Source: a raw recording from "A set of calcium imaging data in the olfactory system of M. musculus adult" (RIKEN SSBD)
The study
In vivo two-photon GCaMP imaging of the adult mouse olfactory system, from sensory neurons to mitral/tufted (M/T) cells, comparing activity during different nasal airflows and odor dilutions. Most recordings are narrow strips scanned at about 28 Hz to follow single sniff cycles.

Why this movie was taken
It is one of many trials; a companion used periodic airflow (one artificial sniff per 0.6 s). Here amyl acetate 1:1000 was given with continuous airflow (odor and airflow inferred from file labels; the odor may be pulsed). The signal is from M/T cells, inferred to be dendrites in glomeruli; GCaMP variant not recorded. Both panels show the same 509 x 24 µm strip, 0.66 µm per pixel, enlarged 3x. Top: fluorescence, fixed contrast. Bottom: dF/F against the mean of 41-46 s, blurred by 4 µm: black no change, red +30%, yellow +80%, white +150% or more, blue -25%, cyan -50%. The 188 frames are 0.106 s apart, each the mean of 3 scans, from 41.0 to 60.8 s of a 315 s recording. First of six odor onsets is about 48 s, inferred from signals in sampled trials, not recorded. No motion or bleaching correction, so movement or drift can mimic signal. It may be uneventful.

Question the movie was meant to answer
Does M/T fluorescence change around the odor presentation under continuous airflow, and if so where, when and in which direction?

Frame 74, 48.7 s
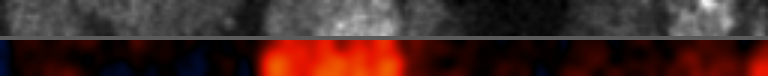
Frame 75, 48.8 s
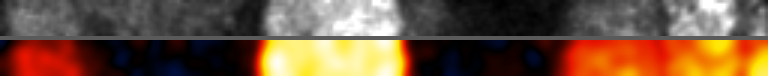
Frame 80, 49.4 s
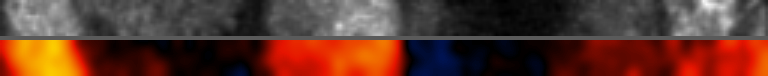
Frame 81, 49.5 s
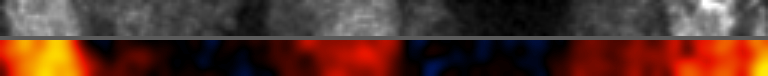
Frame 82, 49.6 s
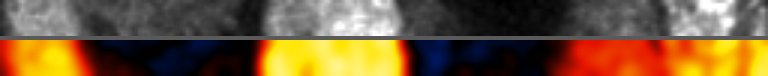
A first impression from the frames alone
Under airflow labelled continuous, M/T tufts fire two shared bursts about 0.7 s apart and then no third. Seen: the middle glomerulus peaks at about 48.95 s (130-140%) and 49.7 s (120-130%), falling to about 10-20% between them. No burst occurs near the next expected time of 50.4 s; suppression is seen instead. The second burst is nearly as large as the first, which argues against strong receptor adaptation. Continuous airflow should remove sniff-locked drive (airflow label inferred), so something else paces or gates the input: pulsed odor, residual breathing or pressure changes, or a circuit cycle of excitation, periglomerular inhibition and rebound.

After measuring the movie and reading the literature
One odor, two flashes, no detected sniff rhythm
In one odor presentation in one mouse recording labelled as steady nasal airflow, all five responding patches of the olfactory bulb lit up twice about 0.5-0.75 s apart and then stopped, with no sniff rhythm detected beforehand; whether the odor came in two waves or the brain circuit made the gap is untested.

The deciding tests could not be run: there is no record of odor, flow or breathing, no sensory-axon movie under this flow, and only one of six presentations. What follows separates what is seen from what is untested.

Seen. Sniffing normally breaks odor input into packets, so steady airflow might be expected to give one sustained response. Instead, five of five responding regions brighten twice, in the one presentation available. The middle glomerulus peaks at 48.95 and 49.69 s and nearly returns to baseline between (color-panel dF/F 1.33-1.43, 0.09-0.20, 1.21-1.33). The second burst is nearly as large only there and, roughly, in R3; R1 reaches about half and the left region merely dips. No third burst follows, but the test detects only one above about 0.2-0.4 dF/F. Undershoot is clear in three of five regions, weak in one and absent in one.

Artefacts are unlikely. Frames are unique, displacement is unchanged, and a non-responding region moves opposite to the middle one. Averaging three scans blurs timing but cannot make this trough; clipping can exaggerate the second-to-first ratio. The label is right as far as signals show: the periodic companion carries a strong 1.67 Hz rhythm and this movie has none above about 0.02 dF/F.

Untested: the cause. Second-burst half-rises fall within 0.09 s in all five regions, which suits a second wave of odor or flow, or a network-wide restart. Glomeruli do not copy one waveform: the middle one has the longest interval, 0.77 s against 0.64-0.72 s here, and 0.83 against 0.44-0.64 s in the companion. I first read this as a pause that scales with response strength. That failed: rank correlations were 0.2 and 0.1. The order change is also mostly below one frame here, and the left region restarts no earlier than the middle. In the companion the middle clearly restarts late, but sniffs confound it. I therefore put two-phase delivery slightly ahead (0.4) of a bulb circuit pause (0.35). If the odor lasted about 1 s (inference), the missing third burst needs no explanation; two events do not define a rhythm. Strong receptor adaptation is disfavoured only for the middle region.

Known work. The likely source, Iwata and colleagues 2017, was met only as a citation and may plot this. The nearest paper opened, PMC3027679, reports no slow rhythm under continuous deodorized airflow in rats. Juxtaglomerular offset and rebound responses and glomerular following of odor plumes are also known. What remains new is one instance of two shared odor bursts under airflow labelled continuous. The other five presentations and axon recordings would decide it.

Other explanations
1. Circuit pause and re-excitation in the bulb during a single-phase odor, about 0.35. For: the middle glomerulus has a longer half-rise interval than 4 of 4 others in both movies; in the periodic movie it restarts 0.12-0.23 s after 4 of 4 others. Against, from the added tests: interval does not scale with first response (rank correlation 0.2, p = 0.75 here; 0.1, p = 0.87 companion; n = 5 each); here the middle half-rise is later than R3 (0.056 s) and R2 (0.026 s), unresolved from R1 (0.009 s), and earlier than the left point estimate, all under one frame. Its longer interval here comes mainly from leading burst 1.

2. Odor-offset response, about 0.1. Offset and rebound responses to isoamyl acetate exist in juxtaglomerular cells (PMC3578271). Against: the same regions give both bursts. Offset time unknown.

3. Residual breathing or pressure, about 0.13. No baseline rhythm above about 0.02 dF/F, but one visible only with odor is not excluded.

4. Label swapped, about 0.01: refuted by the two spectra.

5. Motion, focus, gain or display artefact, about 0.01.

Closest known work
Nearest, PMC3027679 (opened, passages): rat, double tracheotomy. Same: continuous nasal airflow gives no slow bulb rhythm, and it states that mitral cells then fire continuously. Differs: electrophysiology, and the continuous-flow test was of deodorized air. Left as new: two shared bursts to odor under airflow labelled continuous, in M/T tufts, one presentation.

PMC3578271 (opened, passages): offset and rebound responses to odor. Differs: juxtaglomerular cells; no double burst in passages read.

PMC8059884 (opened, passages): glutamate input to M/T dendrites, excitation plus suppression in 3.5% of pairs. Differs: inhalation present.

PMC6597857 (opened, passages): artificial inhalation, M/T suppression after it. Differs: sniff-locked.

PMC8127944 (opened, passages): M/T glomerular signals follow plume fluctuations, so a two-wave odor could give two bursts. Differs: plumes, wide field.

PMC13330860 (opened, passages): human bulb theta, sniff-triggered, 2-8 Hz.

PMC10957668 and PMC12236928: opened, no matching passages.

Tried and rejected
- Pause scaling with first response: rejected (rank correlations 0.2 and 0.1, n = 5 each).
- Order reversal between bursts under continuous flow: mostly sub-frame; resolved only against R3 and marginally R2. Clear in the periodic movie, where sniffs confound it.
- Label error: rejected.
- Residual rhythm before odor or from 54 s: none above null (p = 0.17 and 0.67); limit about 0.02 dF/F.
- Missed third burst: excluded only above about 0.2-0.4 dF/F.
- Duplicated frames, in-strip motion: none. Out-of-plane motion tested only through non-responding regions.
- Indicator decay hiding later input: decay-corrected rate at tau 0.2 and 0.4 s shows two episodes.
- Projection, averaging, excerpting: three-scan averaging cannot create a trough of several frames but does limit timing to about 0.1 s. Display clipping distorts amplitudes and may flatten the first peak, overstating the ratio. Excerpting removed the other five presentations, so repeatability is unknown.
- Ten literature searches: no continuous-flow double burst.

